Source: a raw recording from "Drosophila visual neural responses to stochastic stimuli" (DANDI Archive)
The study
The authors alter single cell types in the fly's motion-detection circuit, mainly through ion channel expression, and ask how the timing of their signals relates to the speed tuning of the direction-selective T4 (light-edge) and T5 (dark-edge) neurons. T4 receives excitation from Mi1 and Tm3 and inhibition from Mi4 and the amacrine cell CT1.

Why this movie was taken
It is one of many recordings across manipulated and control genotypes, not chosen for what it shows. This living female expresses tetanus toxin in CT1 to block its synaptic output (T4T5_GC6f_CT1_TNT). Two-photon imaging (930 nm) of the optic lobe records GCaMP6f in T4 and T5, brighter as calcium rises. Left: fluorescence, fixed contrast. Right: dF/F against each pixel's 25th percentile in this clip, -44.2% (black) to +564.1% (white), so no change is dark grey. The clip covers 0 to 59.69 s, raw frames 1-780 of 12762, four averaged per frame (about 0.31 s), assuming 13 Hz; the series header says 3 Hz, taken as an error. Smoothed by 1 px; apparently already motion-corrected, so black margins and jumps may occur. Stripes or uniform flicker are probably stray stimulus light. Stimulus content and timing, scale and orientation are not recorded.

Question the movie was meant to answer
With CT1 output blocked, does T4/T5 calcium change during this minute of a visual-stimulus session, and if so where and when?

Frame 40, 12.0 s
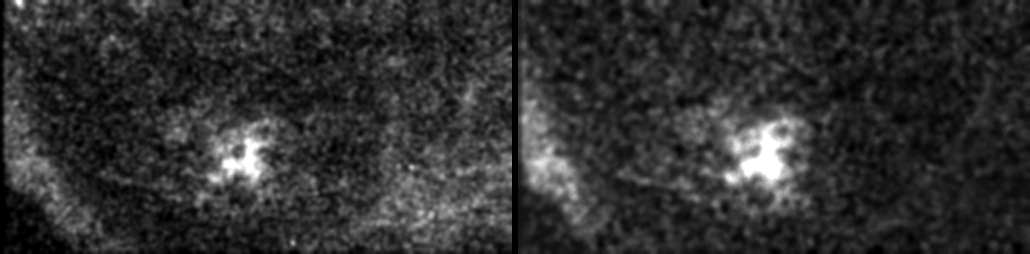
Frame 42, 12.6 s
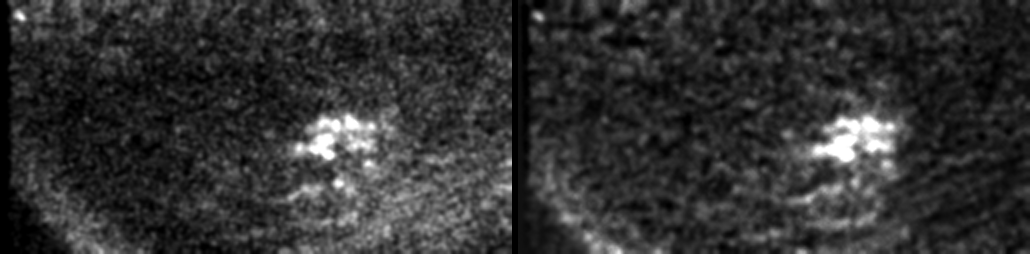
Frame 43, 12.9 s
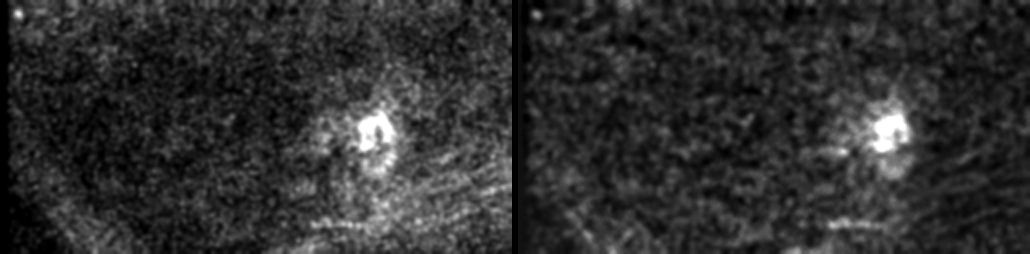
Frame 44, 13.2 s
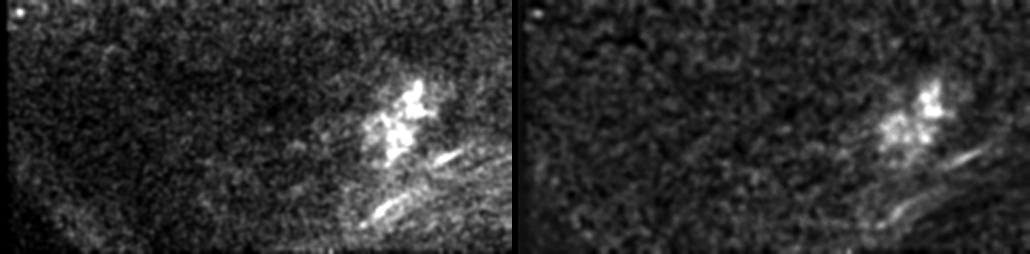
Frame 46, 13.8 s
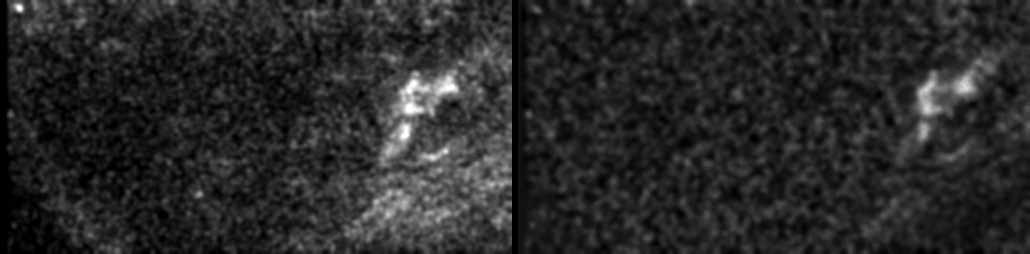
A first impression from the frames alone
A site beside the band seems to be driven twice per light sweep, with mirrored order for the two directions. Seen in frames and notes: in the first light sweep the site peaks at 9.5 s (still bright at 10.2 s), before the far corner at 11.1 s. The same neighbourhood is active again when the wave arrives at 13.5 to 13.8 s. In the reversed sweep it is active at 34.8 to 35.4 s, ebbs at 36.0 s, then peaks at 37.2 s after the corner has gone dark. At 57.8 s it again precedes the corner (59.7 s). A simple one-way retinotopic map explains only one of the two activations: a site at the band end should not lead a wave that starts at the corner. Inference: two cell groups share this spot, one viewing a part of space beyond the corner's receptive fields, or the map is folded here. Alternatives are a response to stimulus onset or offset, a second stimulus feature, or reduced spatial confinement after CT1 block.

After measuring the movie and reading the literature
Spot's mirrored timing mostly fits one viewing position
In one fly, a compact spot in motion-sensing brain tissue lit early when a bright edge apparently swept one way and late when it swept back, as expected if it views one fixed place, but it also lit at other moments that one place cannot explain, perhaps because signals from several cells overlap there.

Limits first. This is one site in one fly, with one passage of each sweep. The stimulus log, receptive-field mapping and later repeats were unavailable, and the source paper could not be opened. Cause, cell identity and any CT1 effect are untested.

Seen. A compact spot beside the fibre band peaks at 9.5, 35.4, 37.2 and about 58 s; the far corner at 11.1, 35.7 and 59.7 s. The spot leads the corner in 2 of 2 such sweeps and has its larger peak after it in the single reversed sweep. The reader's claim of two activations per sweep holds in that reversed sweep (96 of 167 pixels, clear dip) but not in the first: at 13.5 s the adjacent wedge lights, and 0 of 163 spot pixels do.

Inferred. Stray light in two other movies suggests bright edges, then dark edges, crossing the screen. Opposite edges at equal speed predict that a cell's two response times sum to a constant. With the spot left out, 1500 of 1572 pixels and 16 of 18 patches lie within 0.65 s of 46.77 s; the spot's 9.5 and 37.2 s do so in 142 of 143 pixels. Its early/late order therefore fits one fixed viewing position, and a simple retinotopic map does allow the spot to lead.

Against that reading: I took the larger of two reversed-sweep peaks. The 35.4 s peak misses by 1.85 s, and the two failing patches adjoin the spot. The rule is much looser in one other movie and failed or was untestable in the rest. The dark-edge response at 26.2 s trails the bright one by 16.6 s, against 11.4-12.0 s in 1,805 other pixels. One position cannot explain everything.

The reader's idea that more than one cell group shares the spot is plausible for this remainder. Electron microscopy shows T4/T5 fibres crossing strata and bundles without strict order. But the spot's shape is nearly the same at 9.5 and 26.2 s (r 0.91), so separate cells are not resolved; a wide-field cell or folded section remains possible.

Could processing produce it? Four-frame averaging (0.31 s bins) and smoothing cannot create 2-5 s timing differences, and the peaks survive without my filter. A single optical plane with smoothing can merge neighbouring cells, which is the favoured reading. The one-minute excerpt prevents testing repeats.

A CT1 effect is not supported: part of the pattern occurs where CT1 was not targeted, and two other CT1-blocked flies lack it, though planes differ.

The nearest opened paper, PMC8769539, maps retinotopic T4/T5 fields with moving edges. Only the one-site bright/dark mismatch is left as new.

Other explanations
All concern part 2 unless stated; percentages are judgement.
(a) One labelled wide-field or non-T4/T5 cell. For: one compact shape at several edge positions. Against: brief separate peaks, silent at 13-15 s. About 20%.
(b) Folded map or oblique section of a curved neuropil. For: misfitting patches adjoin the site. Not separable here from overlap of cells. About 15%.
(c) Loss of spatial confinement after CT1 block. For: genotype; displaced-delay pixels (over 14.5 s) number 133 here and only 1 of 34 in the one other testable movie. Against: part of the timing pattern occurs with CT1 not targeted; two other CT1-block flies show none. Causally untested; about 6%.
(d) Separate flash or object, or onset/offset response. Against for 9.5/37.2 s: smooth stray-light ramps, no site response at 32-34.3 or 19.5-22.5 s (z 0.2, 0.4). For: 26.2 s falls at the end of the dark sweep, so an end-of-sweep response is not excluded there. About 5% for the pair.
(e) Motion, focus, noise: excluded.

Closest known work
Nearest: PMC8769539 (opened, passages read): GCaMP6f in T4/T5 terminals, ON and OFF edges, receptive fields mapped to visual space; retinotopic, with subtypes covering overlapping regions. Same: type of preparation and the principle behind the mirrored timing. Differs: the passages read describe no CT1 block and no single spot with separate bright- and dark-edge positions. Left as new: only that one-site mismatch, cause unknown.
PMC6797552 (opened, passages): EM of the second chiasm; T4 cell-body fibres cross all lobula plate strata and neighbouring cells' fibres can run bundles apart. Anatomy only.
PMC13211874 (opened, passages): T4/T5 sessions start with ON and OFF edges in four directions. Stimulus like the one inferred; different question.
PMC5582866, PMC5047565, PMC12488493, PMC8371135, all opened, passages read: retinotopy, layers, diagonal motion, eye geometry, CT1 input to T5; none shows this.

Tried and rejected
Double activation of the same pixels in sweep A: rejected, 0 of 163 px. Onset or flash response for 9.5/37.2 s: not supported. Drift: rejected. Separating bright- and dark-edge cell groups by fine pattern: failed, r 0.91. My own 5-px filter as the cause of the peaks: rejected, they persist without it. Both site B peaks on one line: failed, 35.4 s misses by 1.85 s. The mirrored-sum rule in other movies: in rec_15983014 broad (5-95% 44.0-47.4 s, 1165 px); in rec_15982190 r -0.14 on 74 px; the rest have 0-2 px. Displaced dark-edge delay in controls: not testable except 34 px in one movie. Dark pixels of the main movie as a photodiode: contaminated by responses.

